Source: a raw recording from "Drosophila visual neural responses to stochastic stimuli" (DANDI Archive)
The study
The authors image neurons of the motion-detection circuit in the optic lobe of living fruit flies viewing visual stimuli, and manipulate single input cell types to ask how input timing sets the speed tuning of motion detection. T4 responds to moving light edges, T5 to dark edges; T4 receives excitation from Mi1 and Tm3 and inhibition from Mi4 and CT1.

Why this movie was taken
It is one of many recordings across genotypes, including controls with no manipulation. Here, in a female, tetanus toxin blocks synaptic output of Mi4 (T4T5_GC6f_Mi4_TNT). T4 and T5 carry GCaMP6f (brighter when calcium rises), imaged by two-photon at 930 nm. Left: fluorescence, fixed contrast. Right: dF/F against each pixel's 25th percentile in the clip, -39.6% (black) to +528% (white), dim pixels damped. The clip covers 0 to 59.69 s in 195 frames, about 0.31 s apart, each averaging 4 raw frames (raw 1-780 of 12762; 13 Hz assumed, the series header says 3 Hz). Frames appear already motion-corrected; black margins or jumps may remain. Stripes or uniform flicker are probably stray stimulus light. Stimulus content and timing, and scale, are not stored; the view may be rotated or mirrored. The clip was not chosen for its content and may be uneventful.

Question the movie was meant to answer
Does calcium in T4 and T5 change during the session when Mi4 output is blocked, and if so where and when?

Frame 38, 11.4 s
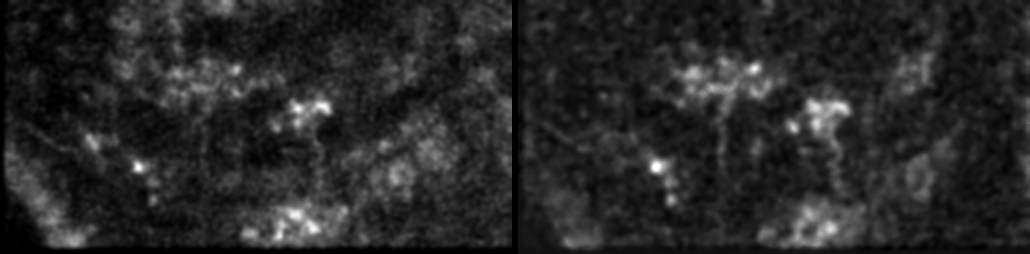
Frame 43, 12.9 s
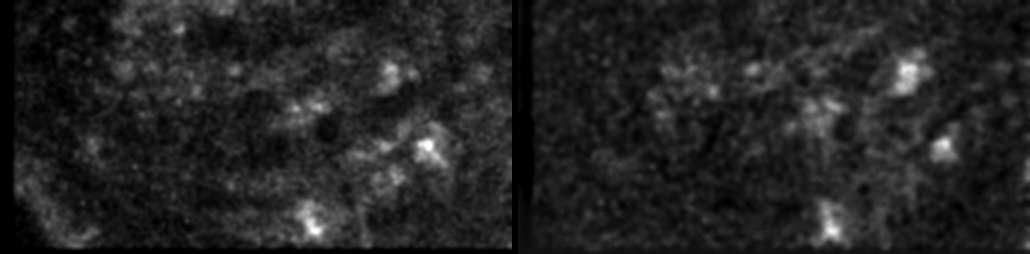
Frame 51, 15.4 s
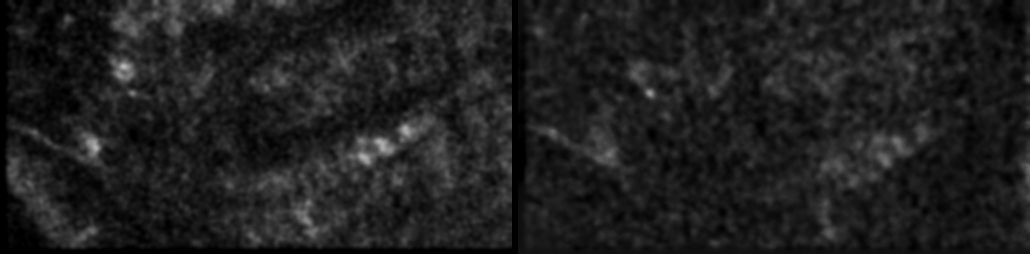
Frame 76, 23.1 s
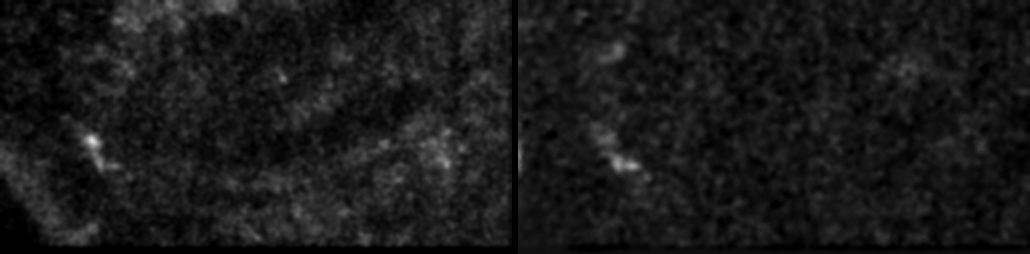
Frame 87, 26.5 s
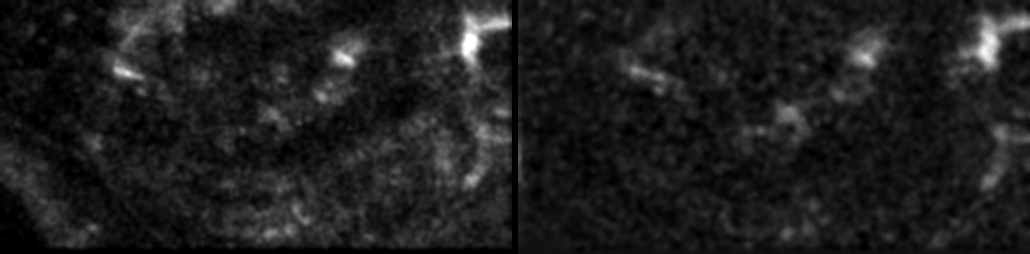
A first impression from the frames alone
Upper arbors at matching places answer two opposite sweeps during brightening. Seen: upper arbors are recruited near to far at 11.4 to 13.5 s and far to near at 34.8 to 36.0 s; the second pass looks weaker and more diffuse, while the lowest cluster and V-shaped arbor are much stronger in the first-direction waves. Known: single T4 cells prefer one direction, and Mi4 supplies inhibition that probably helps suppress the non-preferred direction. Inference: upper arbors are either overlapping opposite subtypes or T4 terminals with weakened null suppression after Mi4 block. The latter would be the effect the experiment seeks.

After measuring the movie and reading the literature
Same arbors answer light edges moving both ways
In one fly whose Mi4 neurons are silenced, 8 of 16 patches in the upper motion-detector region brightened about equally when a light edge apparently crossed one way and then the other, but flies with working Mi4 show such patches too, so the cause is open.

The tests that would settle this cannot be run here: the stimulus is not stored, each direction occurs once in full, layers are not registered, and one fly has the Mi4 driver without toxin. One test came out against the first reader: across the eight two-way sites the order of peaks does not reverse significantly (rho -0.21, p 0.62).

What is seen: in all six flies background light rises and falls at similar times, twice up and twice down. In the main fly and the three without toxin, activity at the two rises travels in opposite directions. The simplest inference is a light edge crossing the visual field and later crossing back. In this fly 8 of 16 upper sites respond nearly equally in both passes, all 8 above the quiet-period noise level. Four large arbors reach dF/F 1.45-2.32, then 0.79-1.90. The pixel patterns of the two passes match, and still do once baseline brightness is removed (8 of 8 above 0.5), whereas a lower band responds with different pixels. Two details fail: the lowest cluster and V arbor are about equal in the first cycle, and the near-edge sites are stronger in the second pass.

What is untested is the cause. T4 subtypes preferring opposite directions end in neighbouring layers. Mixed layers, or cells tuned off the sweep axis, would give two-way arbors with Mi4 intact. They do occur there: 3 of 10 sites in the driver-only fly, 0 of 18 in the Mi1 control and 5 of 21 in the Mi1-slo fly, against 8 of 16, 2 of 10 and 5 of 9 in blocked flies. Selectivity is lower in all three blocked flies in one analysis, but the gap closes at other settings and groups overlap when all sites count. I give the Mi4 explanation under 20%.

Processing could contribute. Averaging four raw frames limits timing to 0.31 s and causes ties. The optical section, whose depth is unrecorded, can merge layers, and smoothing plus twofold enlargement raises pattern matches. The excerpt holds 780 of 12762 raw frames, so adaptation or state between single passes is not excluded. None of this would create responses of this size.

The nearest paper opened, PMC13211874, shows that blocking C2 and C3 raises null-direction responses, and reports weaker effects for direct GABAergic inputs. Left as new is a description of one blocked fly. The source paper could not be read.

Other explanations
(1) Weakened null suppression after Mi4 block, about 18%. For: median |DSI| 0.30, 0.53, 0.31 in toxin flies v 0.60, 0.78, 0.64 in others, the smallest possible one-sided rank p for 3 v 3, 0.05, with boxes I drew by hand; the same pixels respond both ways. Against: at other settings 756 rises to 0.59, equal to the Mi4-driver fly's 0.59; with all sites counted the groups overlap (0.43, 0.58, 0.46 v 0.38, 0.76, 0.57); 696 has only 2 of 10 two-way sites; Mi4-intact flies have 8 of 49; only one fly has the same driver without toxin, and its dark-edge index is 0.36-0.41, no higher than the main fly's 0.38-0.50. (2) Light-onset response of poorly tuned arbors, about 10%. For: the V arbor here leads both sweeps; in 756 only 1 of 5 two-way sites fits the reversal sum; two-way pixels with tA+tB below 44.5 s are 25% and 39% in main and 756, 11% in 696, 0-1% in the others. Against: 7 of 8 two-way sites here fit the reversal sum, though rank order does not show it (rho -0.21, p 0.62). Several simultaneous edges or different fields of view would do the same. (3) Stray light, drift or bleaching, about 2%: steps are 19-26% in the dimmest pixels against 80-230% in the four large arbors; drift under 0.5 px.

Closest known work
Nearest, PMC13211874 (opened): blocking the GABAergic cells C2 and C3 raises null-direction responses and lowers direction selectivity of T4 and T5, similarly in every lobula plate layer, with layers assigned and flies averaged. Different cells, far stronger design. It says that blocking the GABAergic inputs to T4/T5 had weaker effects, citing Strother 2017 and Braun 2023 (neither opened). What is left as new is only a per-site description in one Mi4-block fly, with the cause unproven. PMC5582866 (opened): null suppression in all T4 subtypes, Mi4 on the null side, blocking proposed as a test. PMC7069908 (opened): review, same prediction for Mi4. PMC5047565 (opened): lobula plate regions for 45-degree backward-downward motion rarely overlap those for upward (5.6%) and frontward (3.0%) motion; no Mi4 manipulation. PMC4978522 (title and abstract only).

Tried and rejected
Tests the claim needs and cannot get here: many repeats per direction, four directions to give each site's preferred axis, lobula plate layer registration, the stimulus file, and more driver-only flies. Run and against: rank-order reversal at two-way sites (rho -0.21, p 0.62, n 8; -0.83, p 0.09, n 5 in Mi1 slo; +0.46, p 0.44, n 5 in 756). Run and for: baseline-partialled pattern match (8 of 8). Mixed: the same match in other flies is 0.56 (696, 2 sites), 0.68 (756), -0.10 (Mi4 driver), 0.78 (Mi1 slo), and one-way sites in the main fly also give 0.61, so the measure separates the cases only partly. Rejected: pixel-level dark index suggesting unselective T5 in the main fly (0.29 v 0.56-0.83 in the four others with adequate dark pixels), as site-level values are 0.38-0.60; pixel-wide light comparison (0.44, 0.48, 0.41 v 0.62, 0.69, 0.60), confounded by regions in view; even/odd frame correlation (0.96-1.00), not an independent ceiling.

